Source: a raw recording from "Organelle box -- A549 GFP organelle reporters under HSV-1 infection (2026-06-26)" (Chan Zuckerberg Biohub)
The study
Live A549 human lung adenocarcinoma cells, each well carrying one GFP-tagged organelle marker, are left uninfected or infected with mCherry-tagged herpes simplex virus 1 (HSV-1) at MOI 3, and imaged by spinning-disk confocal every 3 h.

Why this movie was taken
It is one field of an infected well (C3), one of 32 infected fields (wells B3, C3) filmed with this marker, alongside 9 uninfected fields (well A3). Nobody chose it for what it shows. Four panels of the same field: top left, GFP-tagged SLC3A2, a plasma membrane marker (maximum projection, which may not span the whole cell depth); top right, label-free phase, one plane; bottom left, the virus's mCherry, which fills infected cells, one plane; bottom right, Hoechst (DNA), one plane. Seven frames, at 0, 3, 6, 9, 12, 15 and 18 h after virus was added; 0.352 µm per pixel. Contrast is fixed, fluorescence is shown with gamma 0.7 and the brightest parts can saturate. Bleaching, drift and focus are uncorrected. Cells can move, divide or detach unseen between frames.

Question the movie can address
Do the plasma membrane marker, cell shape, nuclei and viral mCherry signal change over 18 h after virus is added, and if so when and in which cells?

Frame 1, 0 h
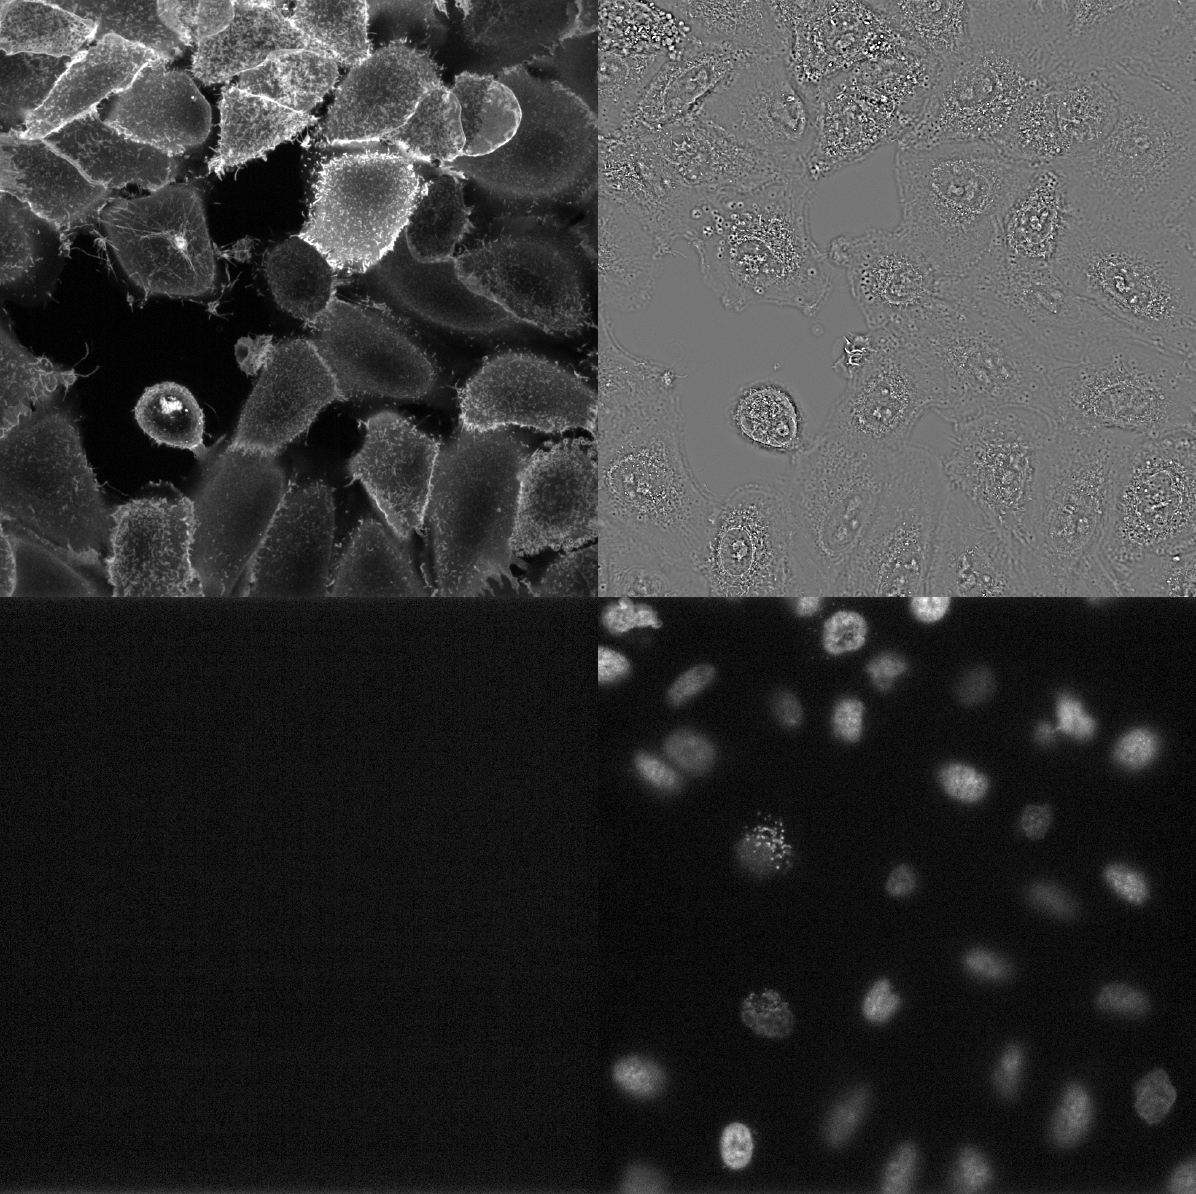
These A549 cells are lung epithelial tumour cells in a baseline state, spread as a patchy sheet with a bare gap, and none yet shows viral gene expression: the mCherry panel is at background. SLC3A2 (CD98hc) is the heavy chain that carries amino acid transporters such as LAT1 to the surface, and it also associates with β1 integrins. Here it outlines cell contacts and studs the upper surfaces with short microvillus-like projections, while fine filaments extend from some free edges. Its level differs widely between neighbours, probably through uneven expression, though cell height and the limited projection depth may contribute.

Most nuclei are smooth ovals, and phase shows nucleoli and granular cytoplasm around them. Two cells are already unusual: a rounded one in the gap has a bright internal SLC3A2 patch, and a spread one at the gap's edge has a bright SLC3A2 focus with radiating strands and Hoechst-positive specks near its nucleus. With no mCherry and no elapsed time, these probably reflect prior stress or debris uptake rather than infection.

From other work, HSV-1 fuses with host membranes, sends its genome to the nucleus and takes over transcription. At MOI 3, about 95% of cells should receive infectious virus if it distributes randomly, so the movie asks when each cell turns on mCherry and whether surface, shape and nucleus then change.

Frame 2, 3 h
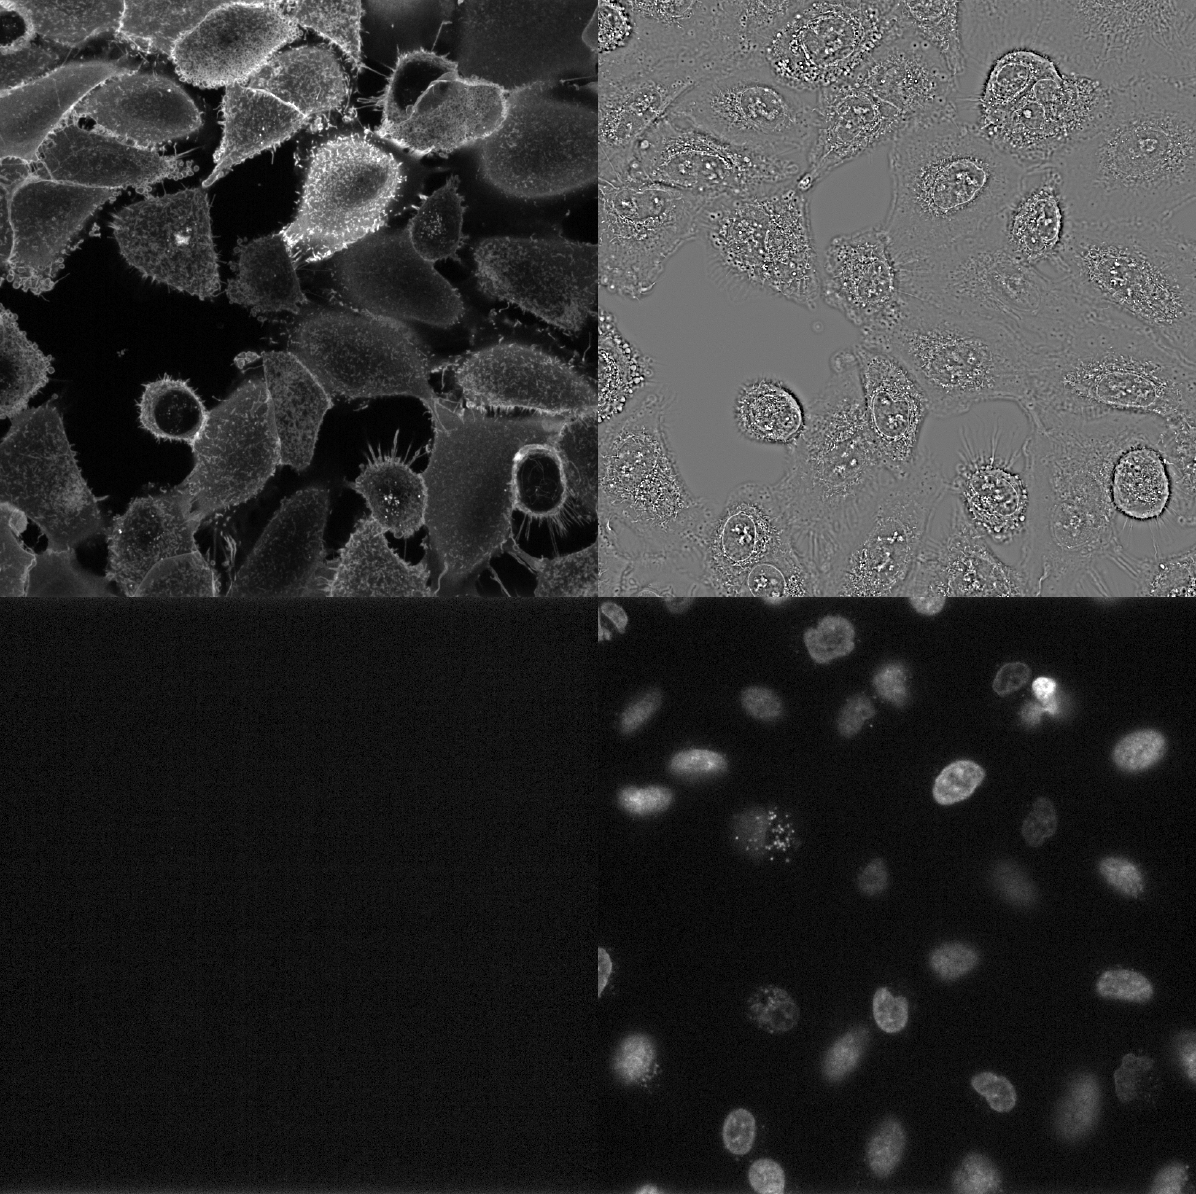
The cells are remodelling their edges and adhesions before any clear viral reporter: mCherry is at background, apart from a barely measurable trace in the rounded gap cell that could be autofluorescence. At 3 h, this fits virus entry and early gene expression below detection, but it does not show which cells are infected.

A few cells have contracted. One near the lower edge has pulled in, trailing long SLC3A2-positive retraction fibres and gaining internal puncta, perhaps endosomes. Another, farther right, has rounded while its dim, flecked nucleus shows no condensed chromosomes, arguing against mitosis. Several cells facing the gap now carry small ring-shaped membrane swellings, probably blebs. Early infection, loosening adhesion and cortical actin, is the likelier cause: two other infected fields also show more contracted cells by 3 h, whereas two uninfected fields do not. Those lie in another well, so a handling difference is not fully excluded.

The rounded gap cell has lost its bright internal patch, and the spread cell its radiating strands but not its central focus, so these structures are dynamic or have left the imaged depth. Most nuclei remain smooth ovals. The compact, very bright nuclear body beside a rounded upper-right pair may mark a dying cell, though nuclei there were already irregular at 0 h.

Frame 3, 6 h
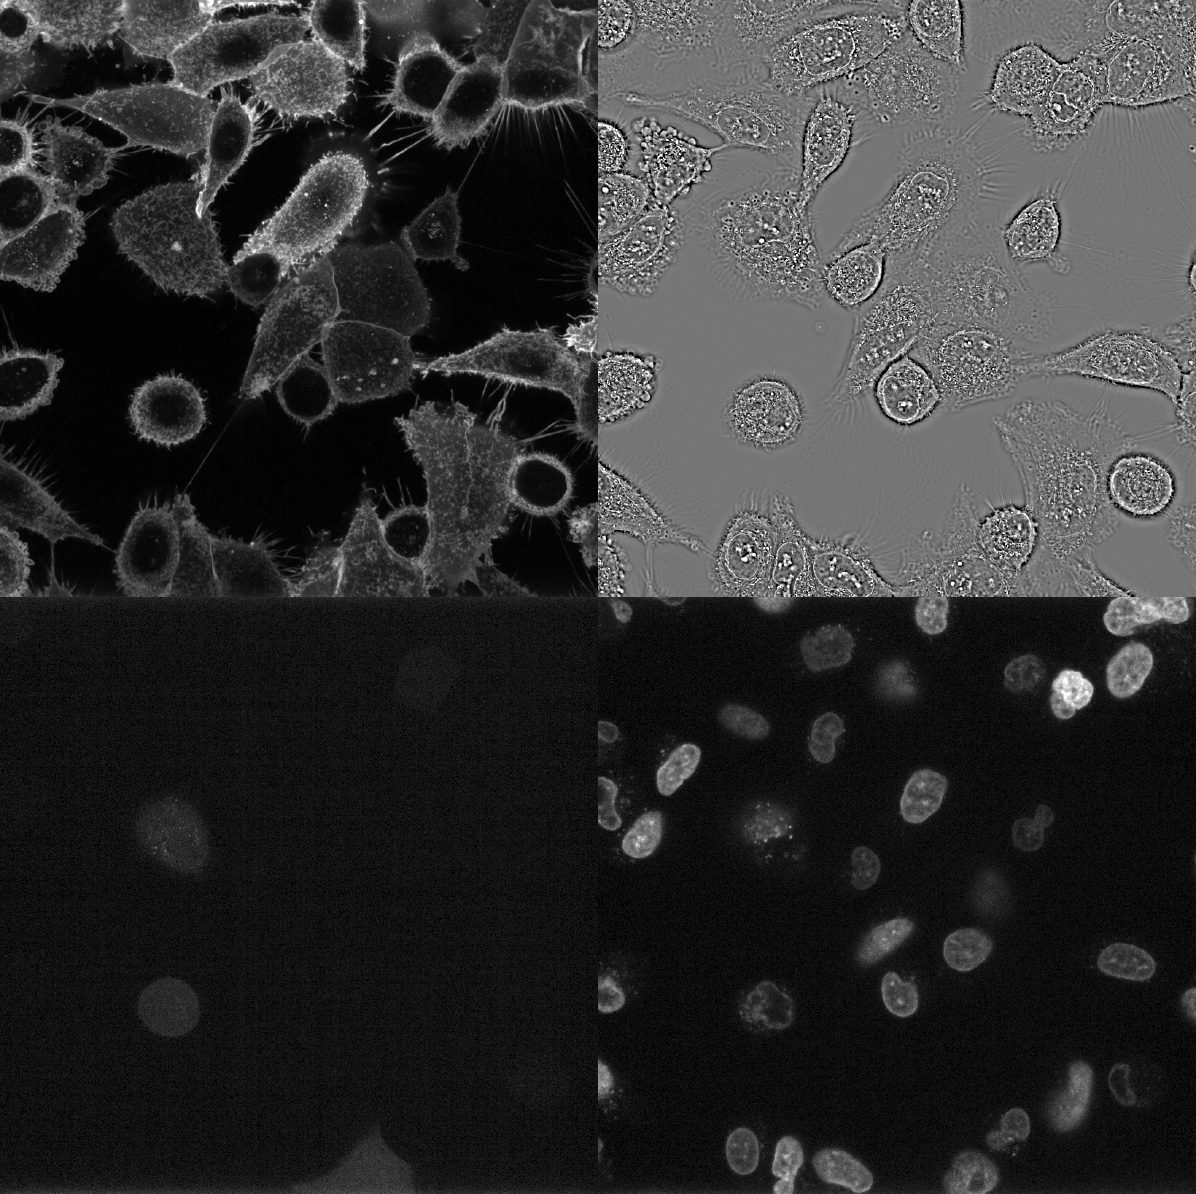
The first cells have switched on detectable viral expression, while many more are pulling in and losing their neighbours. mCherry is weak but clear in the spread gap-edge cell, the rounded gap cell and a pointed cell at the lower edge, and barely visible in the left cell of the upper-right pair and the rounded lower-right cell. The first two already looked unusual at 0 h; prior stress may have favoured expression, but that is a guess from two cells.

Contraction is much wider than mCherry: reporter-negative cells have also narrowed or rounded, leaving SLC3A2-coated retraction fibres and wider gaps, and cell cover has dropped from 87% to about 64% of the field. Uninfected fields of the same experiment instead fill in to about 90%, so infection still below reporter detection is the best explanation, through collapsing adhesions and actin. The spread mCherry-positive cell stays flat, with longer surface projections.

In the rounded gap cell, Hoechst now outlines an irregular, hollowed nucleus, and in the rounded lower-right cell a crescent-shaped rim, consistent with viral replication compartments pushing chromatin outward. Fainter rims appear in several other nuclei, but hardly any in uninfected cells. The very bright upper-right nucleus is now larger and lobed in an intact cell, weakening my suggestion that it was dying.

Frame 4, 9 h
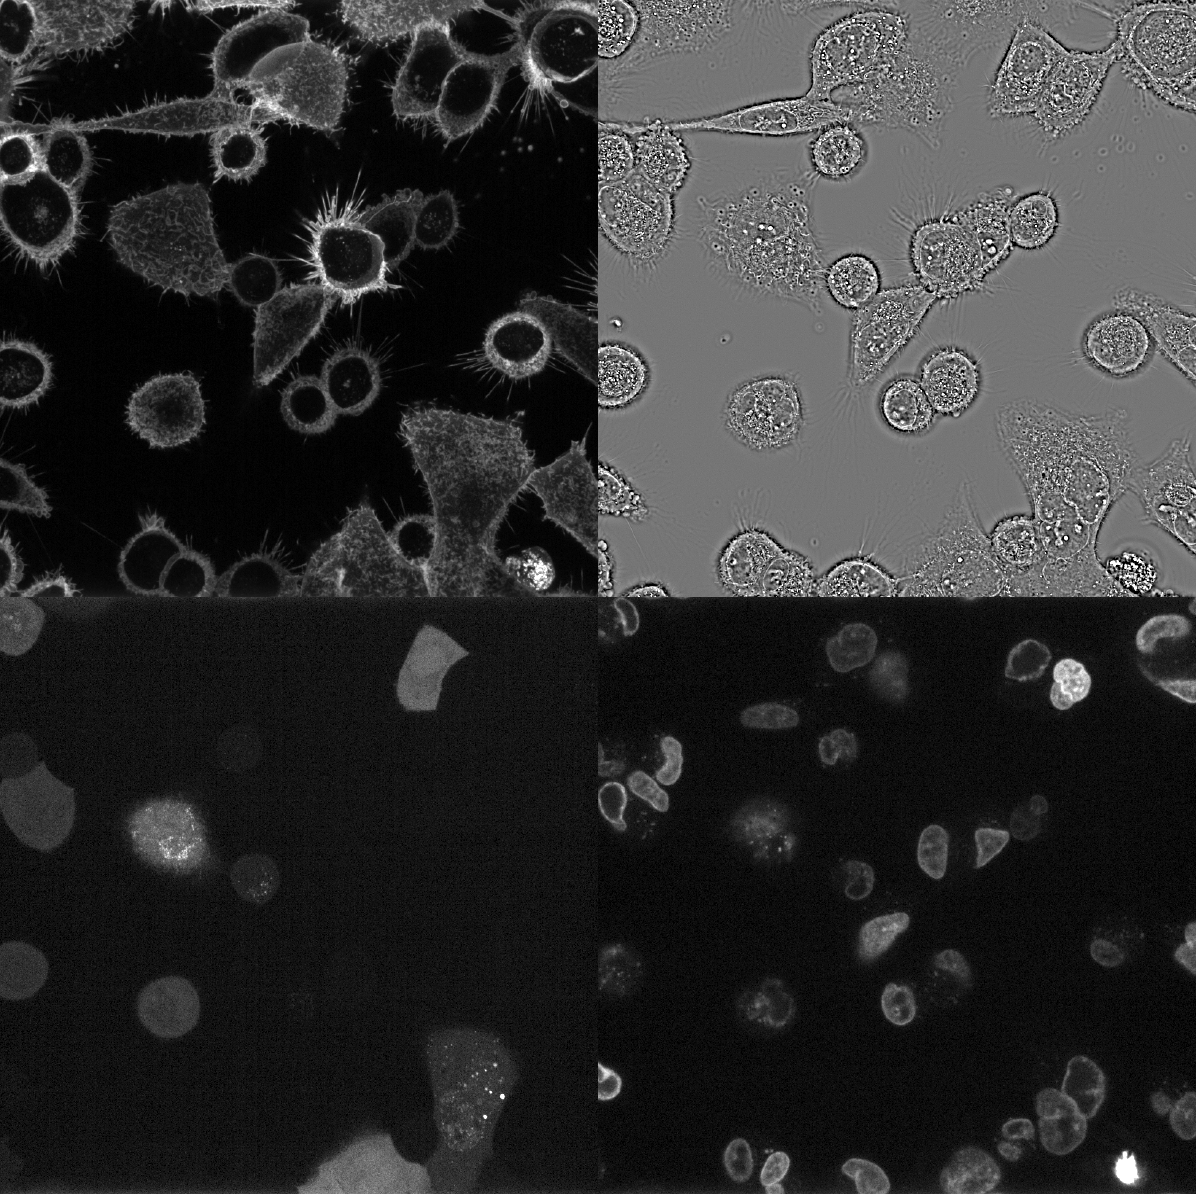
Viral expression is now reaching cells that had already contracted before showing any reporter, as well as strengthening in most early starters. The large cell and the round cell at the left edge, and the small round cell below the gap-edge cell, had pulled in by 6 h without clear mCherry and are now positive. Some of the earlier rounding was therefore infection below detection. The relation is still loose: the gap-edge and pointed lower-edge cells are bright yet flat, while the cell with the strongest SLC3A2 has balled up, leaving radiating retraction fibres, with no detectable mCherry. Unequal genome dose or host state could explain the uneven onset; in other work at MOI 5, HSV-1 reporter onset varied by more than 3 h between cells (PMC5671993).

In the clearly positive left cell of the upper-right pair, Hoechst has shifted to a nuclear rim, again consistent with replication compartments displacing chromatin. The flat lower-right cell has turned positive, with bright mCherry puncta. The weakly positive rounded cell that touched it at 6 h is no longer there, and an extra rimmed nucleus lies within the flat cell's outline; fusion is a good candidate, but overlap or movement would look similar. Next to it, a small cell with condensed, intensely Hoechst-bright DNA and vesicle-like SLC3A2 is probably dying, without visible mCherry.

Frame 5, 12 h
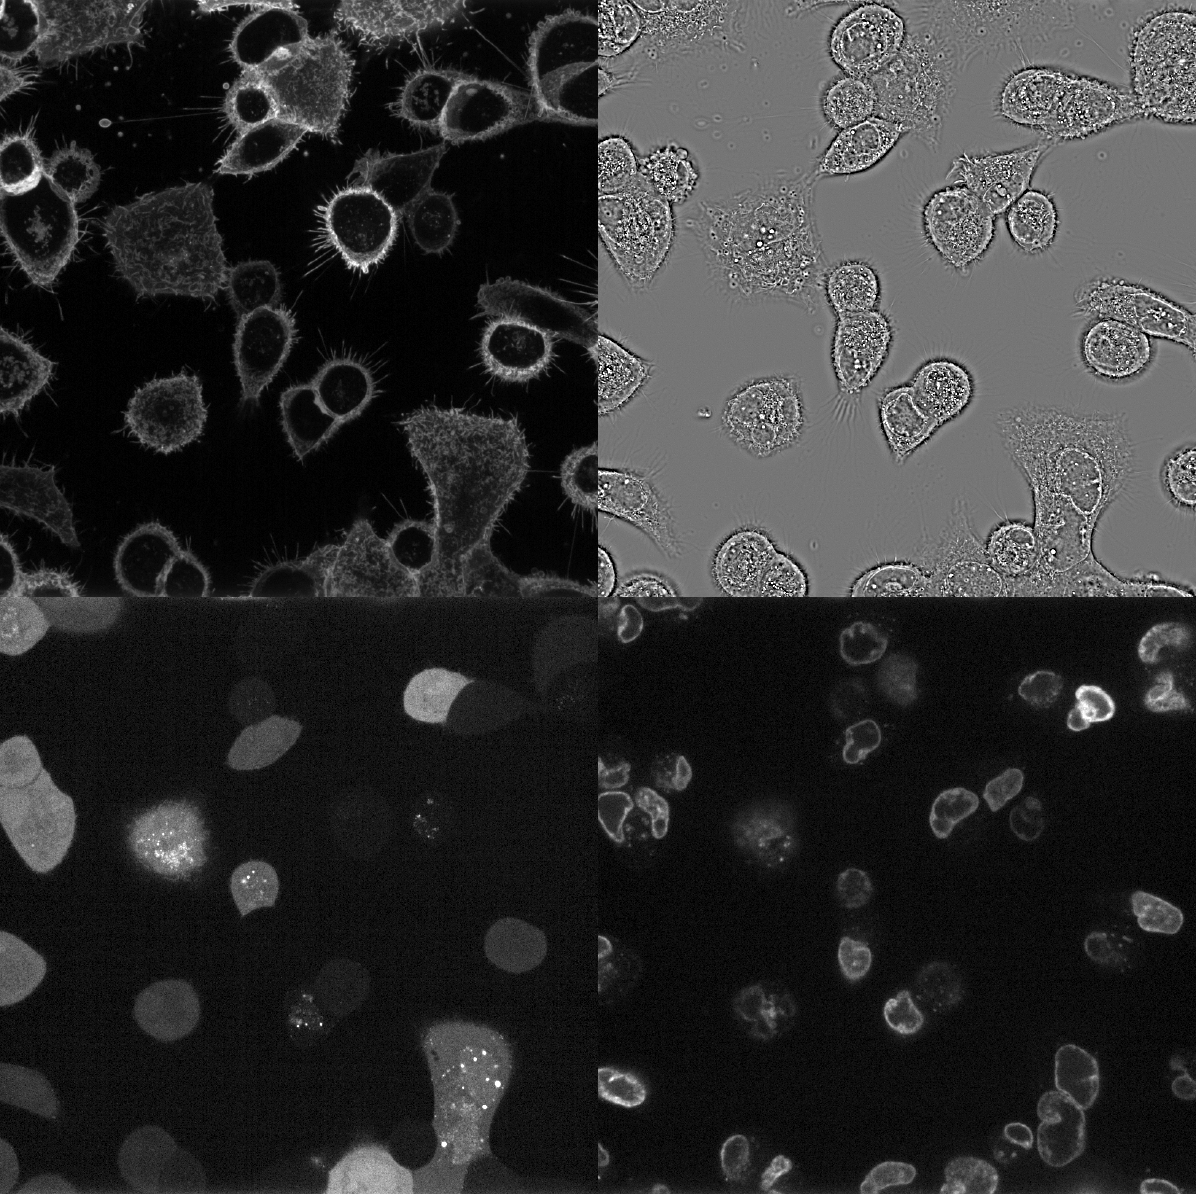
Viral expression keeps reaching cells that had already rounded, and one rounded cell has spread again. The rounded cell near the right edge is now clearly mCherry-positive, and the strongest-SLC3A2 cell shows a trace, so rounding without reporter was at least partly slow rather than stalled infection.

Two neighbours near the top have changed in opposite directions. The long spindle cell has pulled in its process and balled up, leaving a thin retraction fibre, with only weak mCherry. The small round cell that lay beneath it, recognizable by its two-lobed nucleus, has become pointed while brightening strongly. Rounding is thus reversible, and not a simple readout of reporter level. The gap-edge and lower-right positive cells remain flat. The rounded gap cell, one of the earliest positives, has stopped brightening since 9 h, so early onset does not ensure high expression.

More nuclei, including the re-spread cell's and the enlarged ones at lower right, now have Hoechst-rich rims and dim interiors, consistent with replication compartments spreading inside. Several rounded cells show more internal SLC3A2 puncta, perhaps in endosomes or Golgi.

Bright mCherry puncta also appear in two cells with little diffuse signal; uptake of neighbours' debris, or lysosomal accumulation, could explain them. The condensed lower-right cell is gone, probably detached.

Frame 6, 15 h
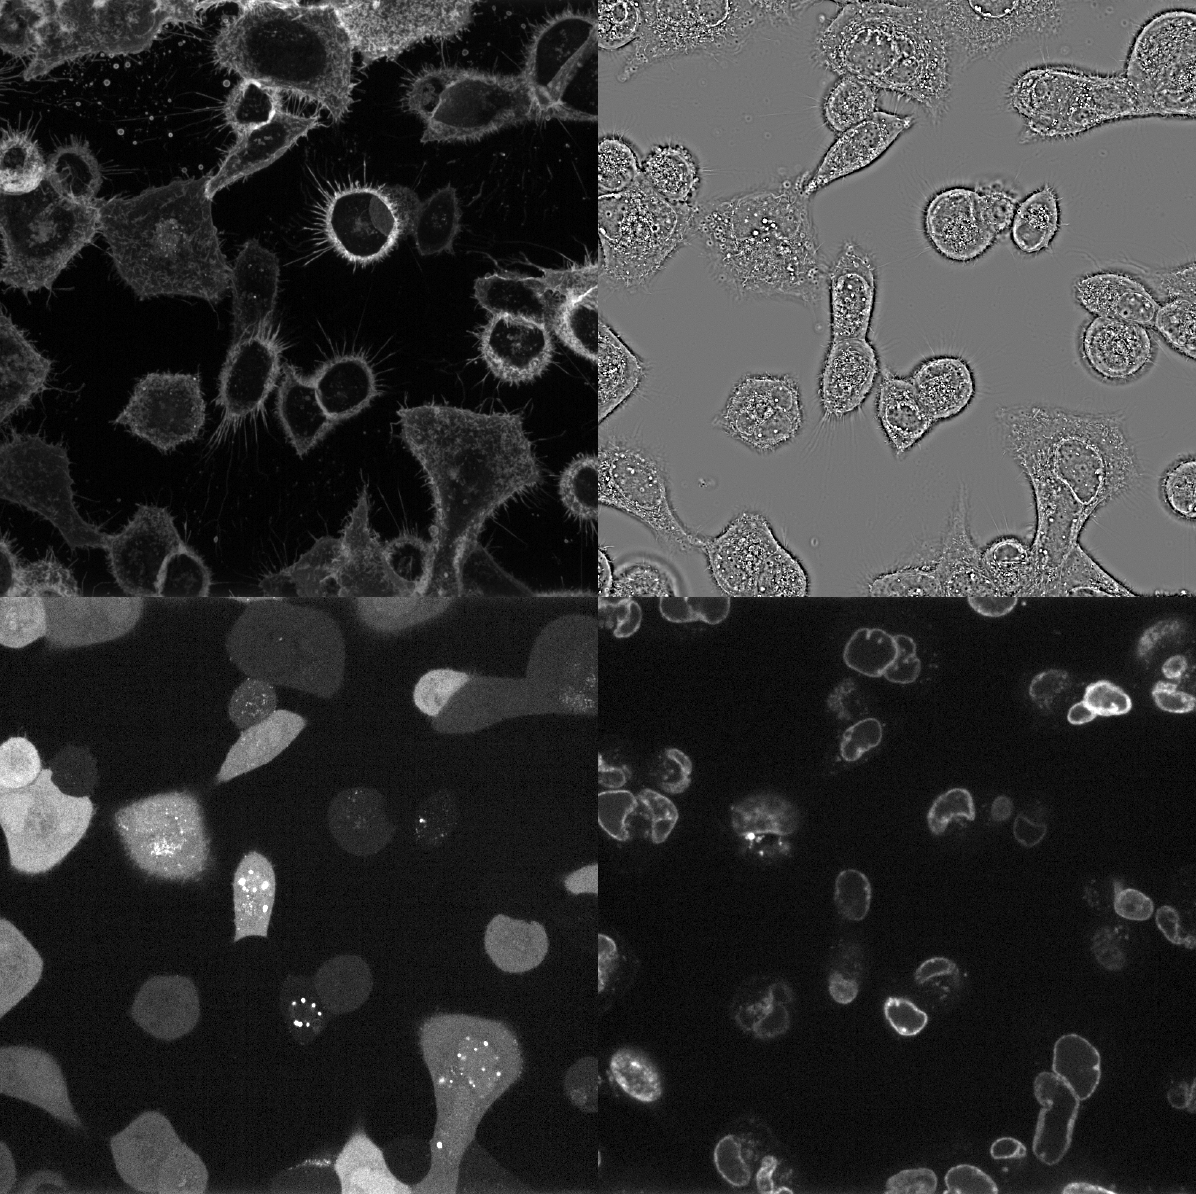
Contraction is proving reversible in more cells even as viral expression climbs. The large left-hand cell, the small cell below the gap-edge cell and the bottom-left pair have brightened in mCherry while becoming angular or elongated, so rounding is not a one-way step to detachment. Re-formed adhesions or a reorganized cytoskeleton could explain this; in other work the viral pUL7-pUL51 complex stabilizes focal adhesions and slows rounding (PMC5215335), though nothing here reports it.

Near the top, a rounded cell and its spread neighbour have lost the SLC3A2 boundary between them. One broad outline, evenly weak in mCherry, now holds adjacent nuclei, making fusion a good candidate; viral glycoproteins can drive it, but overlap after flattening remains possible.

The strongest-SLC3A2 cell stays round and is now clearly, if weakly, positive, with a deeply indented nucleus. That further weakens stalled infection. Its spread neighbour has contracted to a small blebbed body with no more than a trace of mCherry. Its small nucleus is smooth rather than condensed and bright, so this may be another contraction rather than death.

In a weakly positive central cell, mCherry puncta have become fewer, larger and brighter around the nucleus. This fits merging lysosomes, though aggregating viral reporter is also possible.

